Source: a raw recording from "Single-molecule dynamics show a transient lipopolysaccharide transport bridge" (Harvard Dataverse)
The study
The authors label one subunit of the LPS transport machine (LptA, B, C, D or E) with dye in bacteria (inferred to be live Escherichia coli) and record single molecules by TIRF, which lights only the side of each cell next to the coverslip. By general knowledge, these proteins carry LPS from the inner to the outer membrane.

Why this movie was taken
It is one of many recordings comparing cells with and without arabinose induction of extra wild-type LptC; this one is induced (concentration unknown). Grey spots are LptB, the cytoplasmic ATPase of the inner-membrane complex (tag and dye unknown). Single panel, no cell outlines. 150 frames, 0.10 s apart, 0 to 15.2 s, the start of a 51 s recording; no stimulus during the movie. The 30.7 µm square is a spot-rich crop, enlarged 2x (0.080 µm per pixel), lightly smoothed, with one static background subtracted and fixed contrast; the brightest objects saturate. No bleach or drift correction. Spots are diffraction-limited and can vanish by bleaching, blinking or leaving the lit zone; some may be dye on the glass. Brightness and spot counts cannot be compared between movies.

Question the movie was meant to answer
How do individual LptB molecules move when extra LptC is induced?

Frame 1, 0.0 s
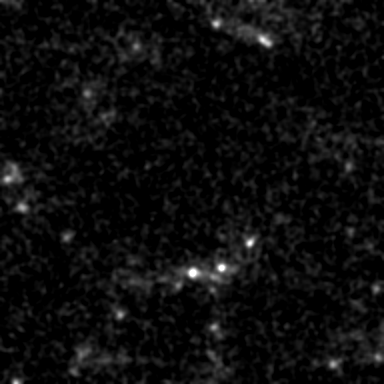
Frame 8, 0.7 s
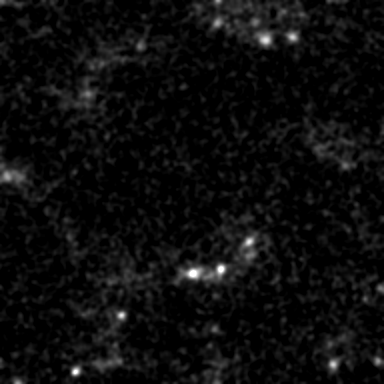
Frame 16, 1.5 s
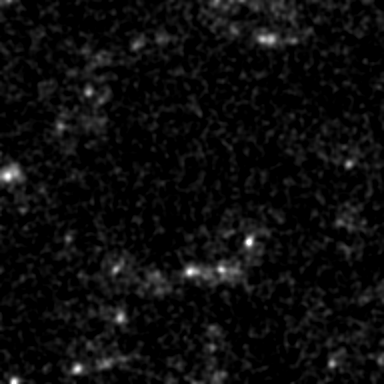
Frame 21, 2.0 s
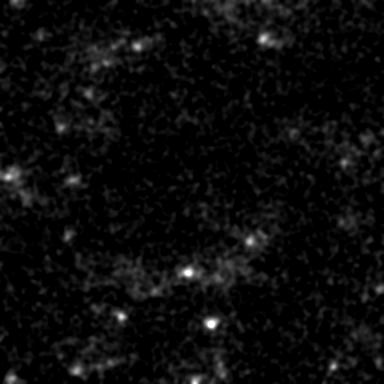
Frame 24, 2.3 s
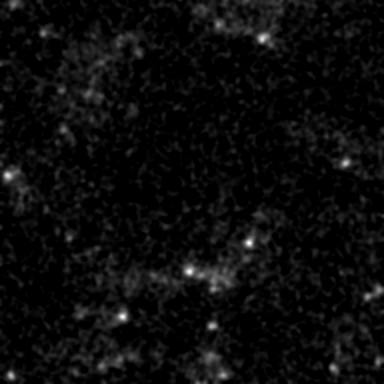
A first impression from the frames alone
Many apparently new LptB spots land on a small set of positions used earlier in the movie. The notes flag mainly the lower-left site, but the pattern looks general. The lower-left site is occupied at 0.0-4.2 s, empty in the middle, and occupied again from about 9 s to the end. One lower-edge site is occupied near 2.0 s and again from 11 to 14.7 s; the other near 3.3-4.3, 6.0, 11 and 15.2 s. An upper-left site shows LptB at about 4, 7-8, 9.5-9.9, 11.6-13.0 and 15.2 s. The far end of the right-hand cell is lit at 5.7, 8.7 and 15.2 s. Returns fall within roughly 0.2-0.6 µm. Inference: fixed outer-membrane acceptors (LptD-LptE) could hold successive inner-membrane complexes, giving the envelope a few lasting docking addresses. Alternatives are one blinking dye per site, or a few patches where the cell touches the lit zone.

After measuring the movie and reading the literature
Bacterial protein spots reappear near their earlier positions
In one movie 48 of 122 newly appearing LptB spots began within 0.3 µm of an earlier one, far more than random placement gives, but tracking breaks, flickering molecules and uneven visibility can explain most of this, and docking at lasting addresses was not tested.

LptB powers export of lipopolysaccharide from the inner membrane. If its complexes kept binding a few fixed outer-membrane partners, new spots should land where earlier ones vanished. The decisive tests, an LptD label, fixed cells and the dye's own blinking, could not be run, so docking is untested.

What is seen: in the main movie 48 of 122 new tracks began within 300 nm of an ended one, against 6% for random placement. Clustering of starts occurs in 5 of 5 other movies, two of them uninduced, so it is not specific to extra LptC.

The sites are less tidy than described. Of 13 tabulated places, 5 show a gap of at least two seconds followed by another track; others are persistent, dim in the middle, or one wandering spot. Linking across longer gaps lowers the main figure from 39% to 21%. Fourteen of 112 starts follow real darkness of at least two seconds, where 3.4 or 7.1 are expected depending on the null. Over six movies it is 66 of 504, with 20.8 or 48.8 expected; other3 shows no excess over the stricter null.

Favouring repeat detection: residual light in main-movie gaps, enrichment within 120 nm falling from 4.2 to 1.5 with longer gaps, and brightness matching in main. Speaking against it: return distance does not grow with gap, brightness also matches at 300-800 nm in three other movies, short gaps in other2 are nearly dark, and different spots do coexist within 600 nm.

Could processing produce this? Partly. TIRF projects a curved envelope onto a thin lit zone, favouring tips and edges. Background subtraction clips dim signal to black, so a faint spot can seem to vanish. Smoothing, twofold enlargement and saturation blur neighbours. A spot-rich crop selects crowded places, and 15 of 51 s cuts long dark times short. These could create apparent reuse; they do not obviously create the full excess in main.

The source paper could not be opened. The nearest paper read, PMC11898776, finds LptD all round the cell and infers docking points are not limiting, without testing reuse. Blinking dyes are known to mimic clusters.

Verdict: clustering of reappearances is shown in these six movies. The cause is inferred: repeat detection about 60%, patchy visibility 25%, docking 10%, glass-bound dye 5%.

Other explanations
1. Patchy visibility (envelope parts nearest the glass, cell tips and edges): about 25% as main cause, and very likely contributes. For: localisations line up on edges and tips; the weak-pool null raises expected dark returns from 20.8 to 48.8 of 504; regional brightness matching in other2-other4. Against: main keeps an excess, 14 against 7.1, and a weak pool kept away from tracks hardly changes the main result.

2. Fixed LptD-LptE or other outer-membrane addresses receiving successive LptB complexes: about 10%. For: dark returns exceed both nulls in main; return distance is independent of gap; main keeps 10 pairs within 200 nm at 6.5-15 s, 2.4-fold (CI 1.0-3.9), about 6-7-fold by the a check null. Against: enrichment within 120 nm fades to 1.5 (CI 0.8-2.4); brightness matches across dark gaps in main (r=0.59, n=14); similar clustering without LptC induction. PMC11898776 infers that outer-membrane docking points 'do not appear to be limited'. No LptD signal, so not tested.

3. Dye on glass or immobile debris: about 5%. For: some static spots such as (88,91), and strong persistent enrichment in other4. Against: most named sites lie on cells and their spots move.

4. Drift or global focus/laser flicker: not the main cause. Drift is about 0.1 µm and corrected; mean pairwise intensity correlation of 12 long tracks is 0.03 over 53 pairs.

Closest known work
Nearest opened: PMC11898776 (passages read). Same organism and transport system; LptD-Halo lies all round the cell, poles included, and the authors infer docking points are not limited. It does not follow single LptB molecules or test reuse of a place within seconds.
PMC10842706 (source; could not be opened): same data; treatment of reuse unknown.
PMC5852019 (passages read): inner-membrane TolA takes on confined, clustered outer-membrane behaviour when bridged by ColE9. Same kind of idea; different proteins, no successive occupancy.
PMC6372142 (passages read): Halo-TMR photoswitches repeatedly in bacteria and produces apparent clusters. Same artefact; our dye is unknown.
PMC7536177 (passages read): blinking cycles over several seconds cause overcounting. Same artefact; PALM probes.
Left as new: only return counts for LptB in these movies, not a mechanism.

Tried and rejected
- First detection threshold admitted an estimated 4,934 noise detections in the main movie; raised.
- First return script gave no output; rewritten.
- Exclusion test: coexisting pairs enriched 1.6x against 3.5x sequential at 320-400 nm, but 1.5x against 1.7x at 400-600 nm; inconclusive near the resolution limit.
- Step-size matching uninformative.
- Site (190,380) too near the border to localise.
- Brightness matching dropped as a decisive test: not specific to short distance in other2-other4.
- No report of LptB returning to fixed sites found.

